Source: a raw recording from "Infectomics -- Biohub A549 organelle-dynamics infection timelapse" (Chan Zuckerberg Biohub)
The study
Live A549 human lung adenocarcinoma cells carrying fluorescent reporters were filmed by light-sheet fluorescence and label-free microscopy in three conditions: uninfected (well B2), dengue virus at MOI 5 (B3) and Zika virus at MOI 5 (B4), with 81 fields each.

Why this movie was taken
It is one of many fields collected to record cell and organelle dynamics during infection; it was not chosen for what it shows. This field is from the Zika well. Left panel: CAAX-mScarlet (green, plasma membrane) and H2B-IFP (magenta, nucleus). Right panel: label-free phase of the same field, one plane. No channel reports which cells are infected. There are 11 frames, 120 min apart, from 5 to 25 h after infection (taking the archive's 'hours post perturbation' as the first frame); 0.260 µm per pixel. Virus was added before filming began. Fluorescence is a projection that may not span the cells' whole depth, shown at gamma 0.7 with fixed contrast; the brightest parts can saturate. Bleaching, drift and focus are uncorrected. Fields of one well can overlap, so they are not independent replicates.

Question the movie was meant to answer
What, if anything, changes in the number, shape, membrane and nuclei of cells in a Zika-exposed culture over these 20 h, and when?

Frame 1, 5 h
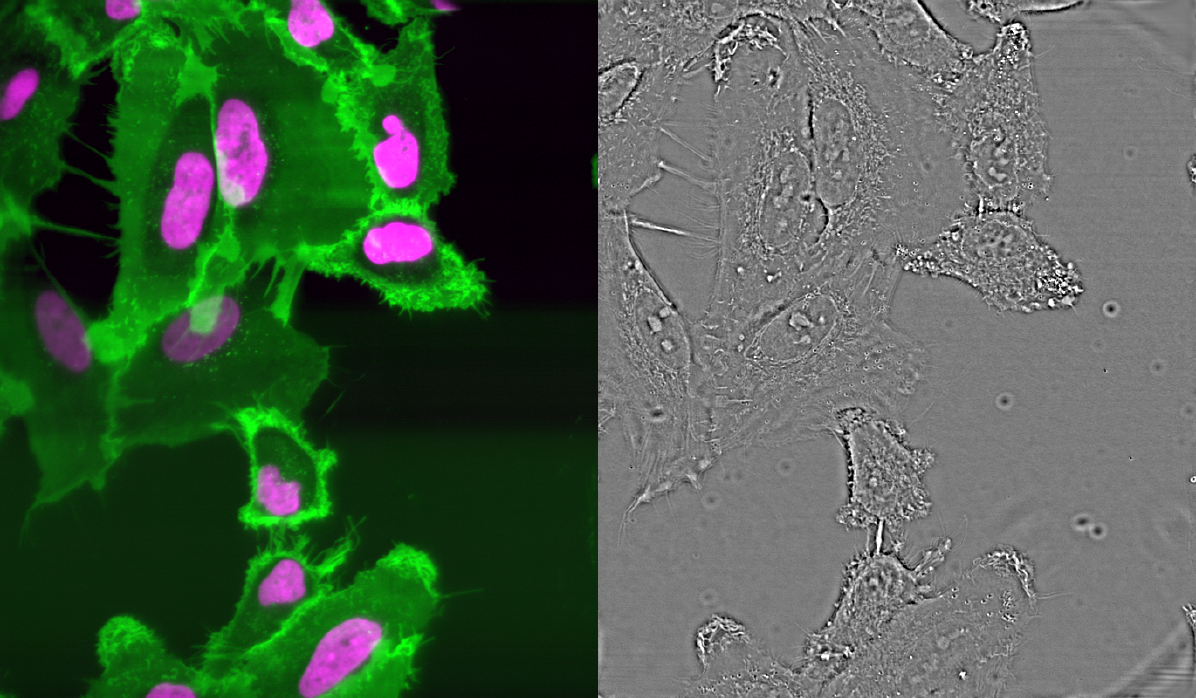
These are A549 lung adenocarcinoma cells, an epithelial line that crawls, divides and keeps loose contacts at low density. CAAX-mScarlet, a lipid-anchored reporter, marks the plasma membrane and some internal membranes, while H2B-IFP marks chromatin. Zika enters by endocytosis and copies its RNA on remodelled ER around the nucleus. In other work, new virus appears roughly 12 to 24 h after entry, and some cells later vacuolate, round up or die. The movie asks whether such changes reach the cell surface and nuclei, though nothing here identifies which cells are infected.

At 5 h the culture looks viable and adherent, with cells in interphase. Large, thinly spread cells share the field with compact ones whose brighter membrane is thrown into microvilli and ruffles, probably because they are thicker and more folded. Thin fibres still tether neighbours across gaps, consistent with retraction or filopodial contact. Nuclei have smooth, uncondensed chromatin, and phase shows prominent nucleoli. One nucleus carries a small bud and another is indented, which is common in aneuploid tumour cells and need not be viral. The uneven H2B signal probably reflects differing expression. I see no mitotic figures, obvious large vacuoles or dying cells, as expected this early even if infection has begun.

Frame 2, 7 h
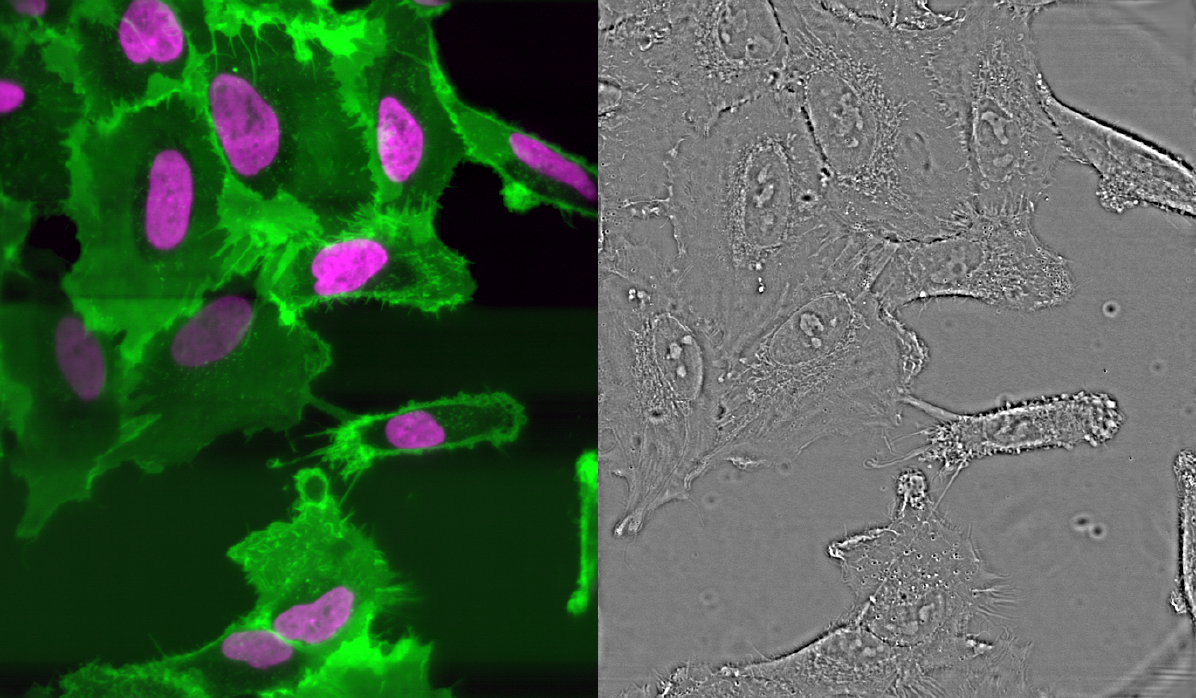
The cells are crawling and spreading, so the culture still behaves as a healthy, motile epithelial line. The compact cell that sat below the group has probably moved about three nuclear lengths into open space. It is now elongated, with small round folds or blebs at the leading end and branched retraction fibres behind, which suggests that actomyosin contraction is pulling the rear off its adhesions. The compact cell above it has flattened: its membrane is less crowded with ruffles, its nucleus looks broader, and finger-like processes overlap its neighbours. An elongated cell has also entered from the open side.

The earlier nuclear bud and indentation are gone from what appear to be the same cells, so they were probably reversible deformations under cytoskeletal load. A spread cell in the lower group now has small dark spots in phase, possibly vesicles or lipid droplets, and not specific to virus. Nuclei remain in interphase with clear nucleoli, and I see no death.

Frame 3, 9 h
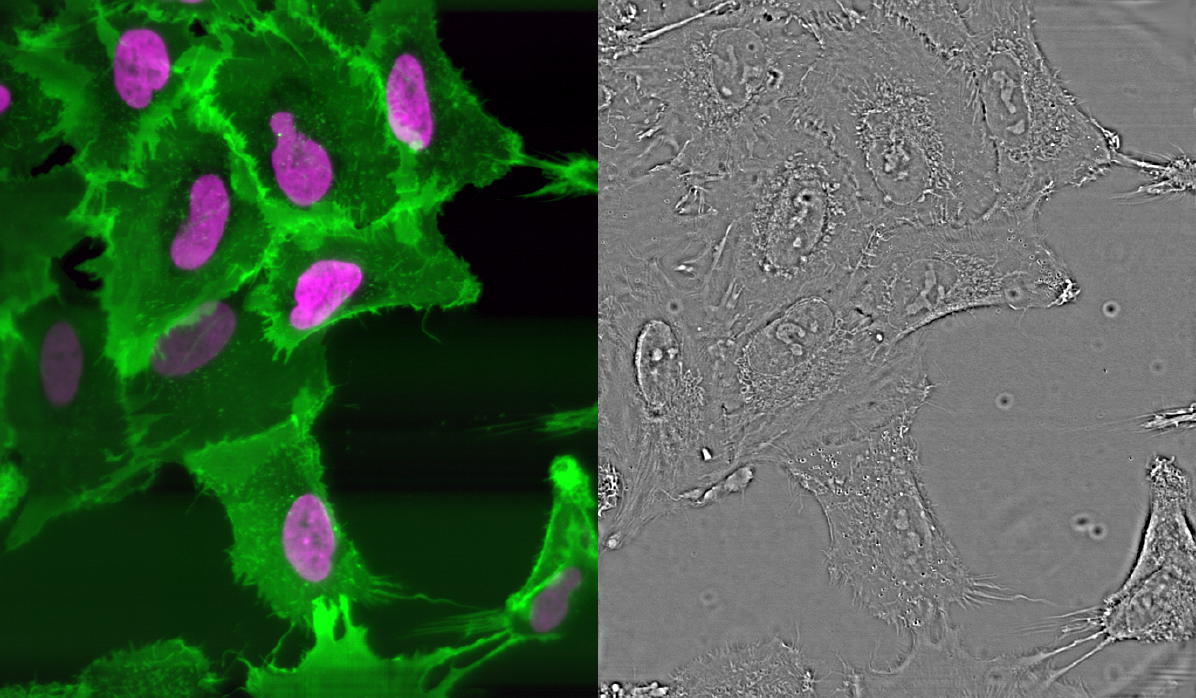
The cells are still migrating and remaking contacts, so cell number in this field reflects traffic more than growth or death. The elongated cell from the gap has most likely crawled out of view: fibres resembling its retraction fibres remain at the field edge, pointing back along its path. This supports the blebbed end having been its front. The spindle-shaped cell beside the upper group has also left, still tethered by stretched membrane.

The speckled cell has advanced about one nuclear length and closed the gap to the upper group, where the cells now abut or overlap. It still migrates and keeps its dark spots, so if those are vesicles or lipid droplets, they have not impaired it.

One upper nucleus now carries a rounded, dimmer bud, probably a chromatin herniation where the lamina is weak or squeezed. Other nuclei are notched or curved. Granules ring several nuclei in phase, as before, and cannot be assigned to viral ER remodelling. I see no mitosis, rounding or death.

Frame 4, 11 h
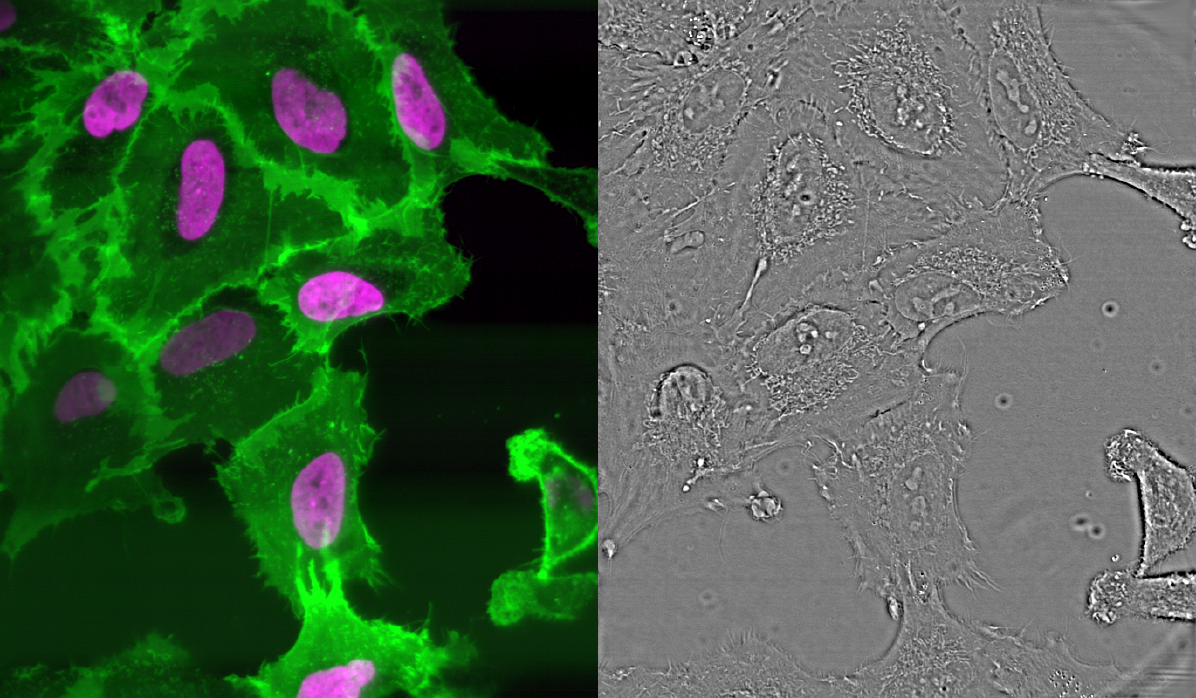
The group is tightening its contacts while cells keep crawling, so I see no loss of adhesion at 11 h. The gaps at the left of the upper group have closed as neighbours spread over them with ruffled, interdigitating edges. A cell at the far side has replaced its thin fibres with a broad process reaching the group. From below, another cell has crawled in, its fingers overlapping the speckled cell, whose dark spots are now less conspicuous, so they do not look like progressive vacuolation.

The budded upper nucleus is smooth again, which favours transient squeezing over a lasting lamina defect. The weakly H2B-labelled nucleus at the group's lower edge has shortened and carries a rounded end with little H2B but more CAAX, matched by a curved rim in phase. This could be a membrane compartment pressing on or overlying the nucleus, or a chromatin-poor bleb. Zika-remodelled ER can indent nuclei in other work, but one frame cannot show that here. No mitosis or death is visible.

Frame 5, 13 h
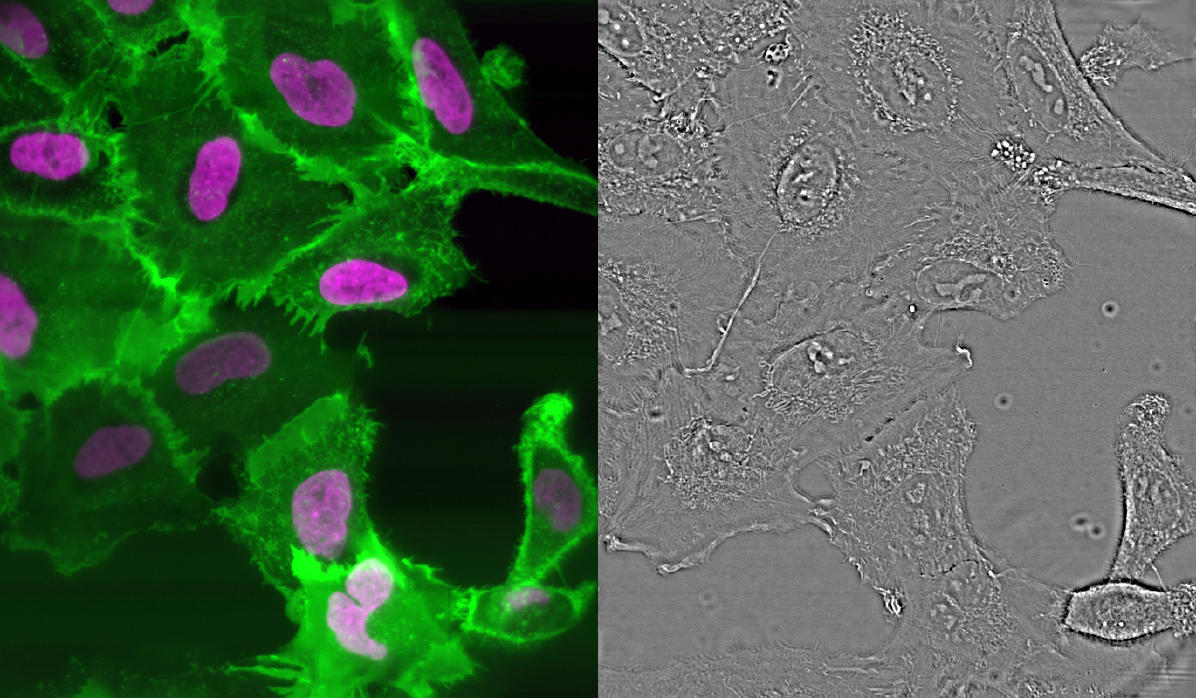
The cells keep crawling and packing together at 13 h, and more nuclei are in view because cells have come in from the edges, with no division seen. The bright cell from below has climbed further onto the speckled cell and now shows its whole nucleus, two lobes joined at a narrow waist. It may be bent by crowding and cytoskeletal force, or it may be two touching nuclei. Its outline was already irregular at 11 h, and its chromatin is not condensed as in mitosis or apoptosis.

The weakly H2B-labelled lower nucleus is a smooth oval again, so its 11 h indentation was transient, which weakens the idea of a stable viral ER compartment pressing on it. Its cell has pulled in its outer margin, which now looks thick in phase.

Across the gap, one cell extends a blebbed process while its neighbour has become compact and thicker but stays attached. That could be contraction, early rounding or detachment; neither mitosis nor death is evident.

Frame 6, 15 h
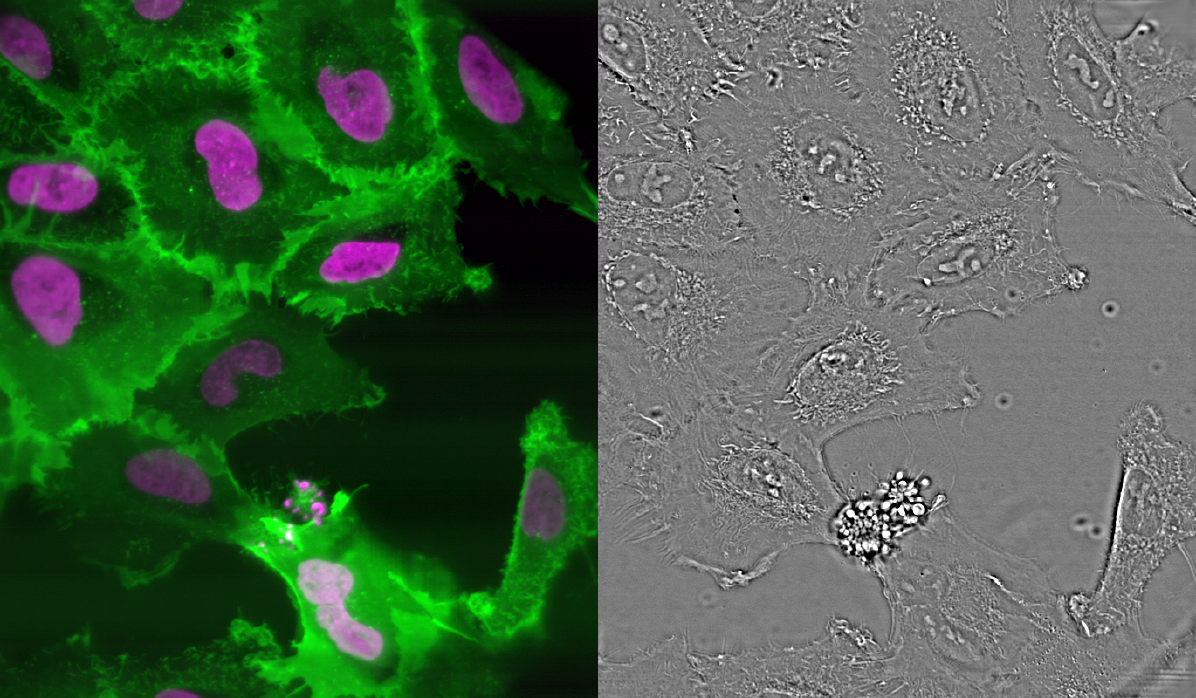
The first clear death in this field has occurred: the speckled cell beneath the lower group has most likely died by apoptosis. At 13 h it was spread with an intact interphase nucleus; now two clusters of refractile blebs sit in its place, carrying small, dense H2B-positive bodies among CAAX-rich membrane. Caspases, chromatin condensation and actomyosin-driven blebbing typically produce such fragments. Some overlap the bright bilobed-nucleus cell, which may be starting to engulf them. Its dark spots had faded by 11 h, so they were no clear warning. Zika could be responsible at this time, but spontaneous death or light stress could also be.

The surrounding cells stay spread and joined, bordering the newly opened gap. One weakly labelled nucleus has bent into a kidney shape around CAAX-positive puncta, perhaps a juxtanuclear Golgi or endosomal compartment; viral ER remains possible. Across the gap, the compact cell has disappeared without visible fragments, so it may have migrated or detached.

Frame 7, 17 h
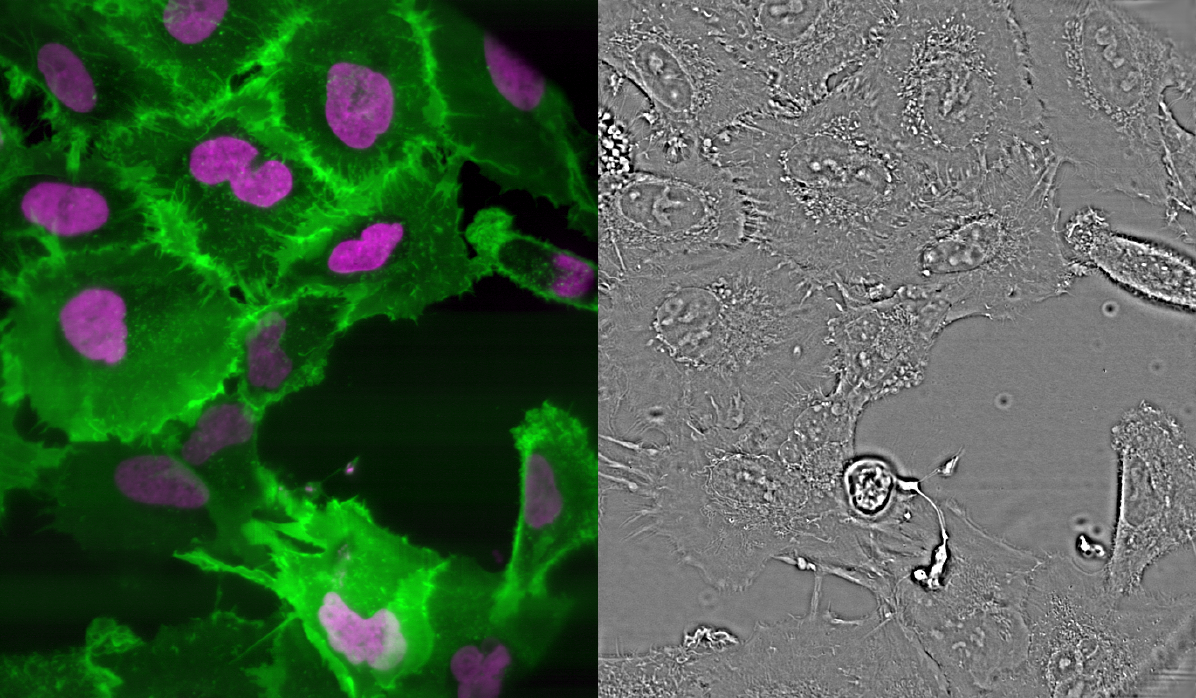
The weakly labelled cell with the kidney-shaped nucleus has probably divided, the first likely division here. Two small, adjacent cells with textured membrane now occupy its place; their faint nuclei match in H2B content to within a few percent, as sisters should. The other faint nucleus beside it at 15 h is still in its own cell, so it supplied neither of them. Mitosis would have fallen between frames, so an immigrant cell remains possible. If this is a division, the cell was still able to cycle, whether or not it was infected.

The apoptotic remains have largely cleared: the bleb clusters have given way to a round refractile body with little reporter signal and a few tethered scraps, some carrying traces of H2B over the bright cell. They may have swollen, lost their contents, detached or been partly engulfed; uptake is not shown. A second bleb cluster at the left edge suggests another death just out of view, or drifted debris.

The bright cell's nucleus has lost its narrow waist, favouring one deformable nucleus. A central nucleus is now deeply constricted, without condensed chromatin. A cell with a cluster of nuclear lobes is entering at the lower right, and a thick, blebbed cell across the gap.

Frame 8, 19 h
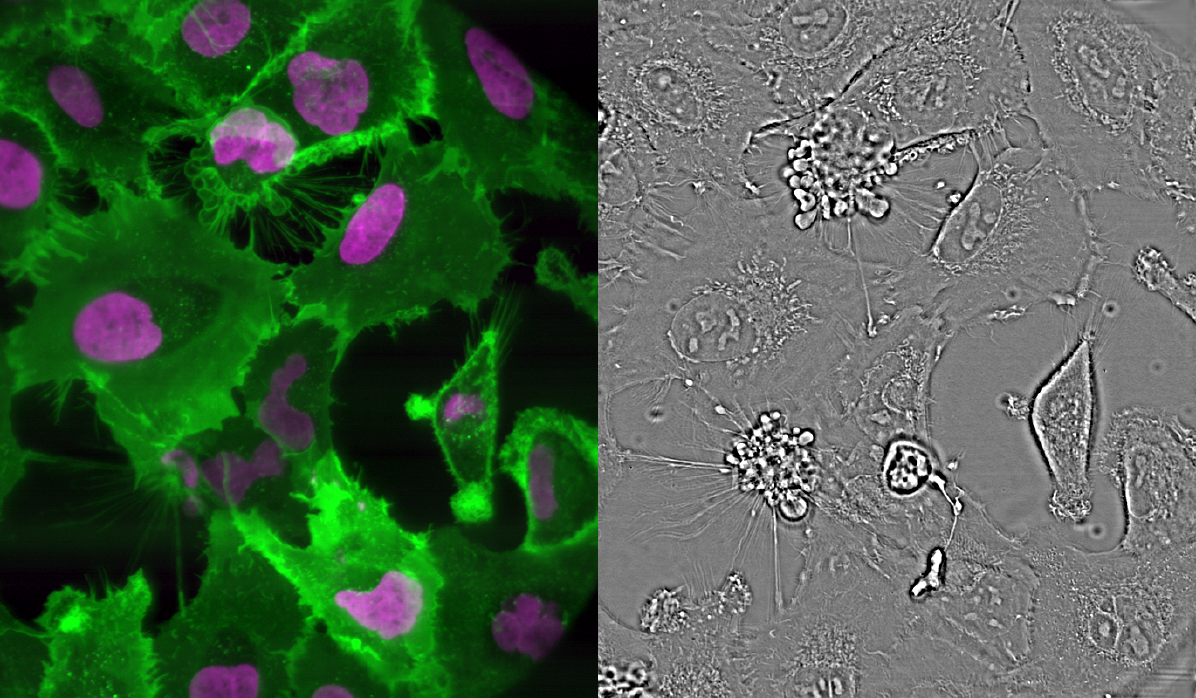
Two more cells are now rounding and blebbing, so loss of cells has become more frequent than before 15 h. The central cell whose nucleus was constricted at 17 h has pulled in to a blebbing mass, leaving CAAX-positive retraction fibres fanned over its former footprint. Actomyosin contraction is probably outpacing adhesion. Its H2B is misshapen but not fragmented, so it may be in early apoptosis. Mitotic rounding is less likely without condensed chromosomes.

The second, a weakly labelled cell in the lower group, has gone further: its broad nucleus has shrunk to a crescent and small pieces beneath refractile blebs, which favours apoptosis. Another bleb cluster lies at the lower left corner. Zika is possible but infection is unproven: in other work at a lower dose, virus output from A549 cells climbs from 16 h, with no visible death at 24 h (PMC8265652).

Neighbours stay spread, and one notched nucleus has relaxed to an oval. The presumed daughters persist with interphase but bent or lobed nuclei. The thick cell across the gap has probably crawled inward, now spindle-shaped with blebbed ends; its H2B forms a crescent around a hollow crossed by CAAX puncta. Part of its nucleus may lie outside the imaged depth. The earlier refractile corpse persists, so clearance is incomplete.

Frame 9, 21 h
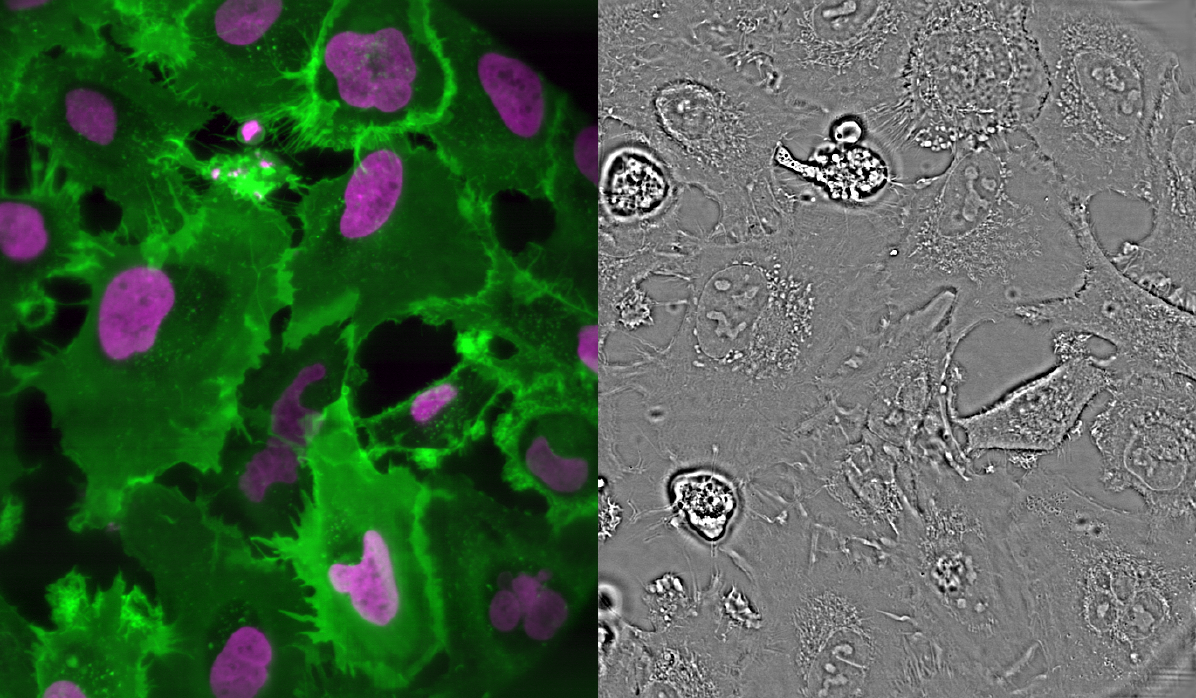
Both cells that were blebbing at 19 h have now died, and the central one can be called apoptotic. Its single misshapen nucleus has broken into several small, dense H2B-positive bodies inside a shrunken, CAAX-rich remnant. The lower cell has become a round refractile corpse with almost no reporter signal, repeating the course of the first death. It may have lost its contents or lifted above the imaged depth. That first corpse is gone from its place, by detachment or uptake. Refractile bodies at the upper and lower left edge could be further deaths or drifted debris.

The survivors are still mobile. The large neighbour has spread lamella across the lower footprint, and the spindle cell has flattened and joined the group, narrowing the gap; its nucleus is a smooth small oval, without the hollow of 19 h. The presumed daughters persist in interphase.

One upper cell now has a thick, granular body and a CAAX-rich rim. It has contracted from about 47 to 35 µm across while its lobed, mottled nucleus has broadened from about 380 to 445 µm². Three deaths in six hours could reflect Zika, light stress or chance. In other work A549 cells given a high dose died by apoptosis around 48 h (PMC7349056), so death now would be early.

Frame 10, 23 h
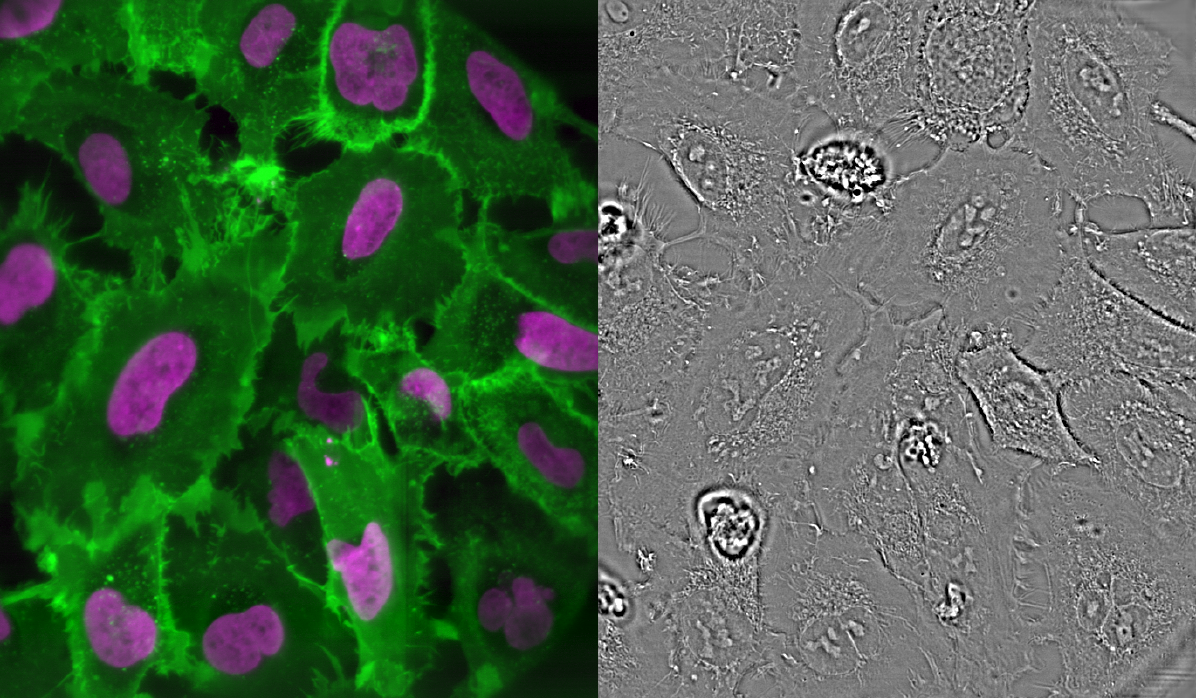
The surviving cells are closing the space left by the deaths, and I see no clear new death between 21 and 23 h. The spindle cell has drawn into a compact polygon while neighbours spread around it, nearly closing the central gap, and cells moving in have covered much of the lower-left opening. The higher nuclear count therefore probably reflects migration.

The central apoptotic cell has lost its visible H2B bodies and most of its CAAX-rich membrane, leaving a refractile corpse like the earlier ones. Small H2B-positive fragments now coincide with a refractile cluster at the tip of the bright cell; they may be debris stuck to its surface or taken up by it.

The thick upper cell has narrowed slightly but stays attached, its lobed nucleus unfragmented, so it has not followed the quick blebbing course. The presumed daughters have separated further, still in interphase despite strongly curved or ragged nuclei. Zika exposure has not stopped these cells moving, though their infection status is unknown.

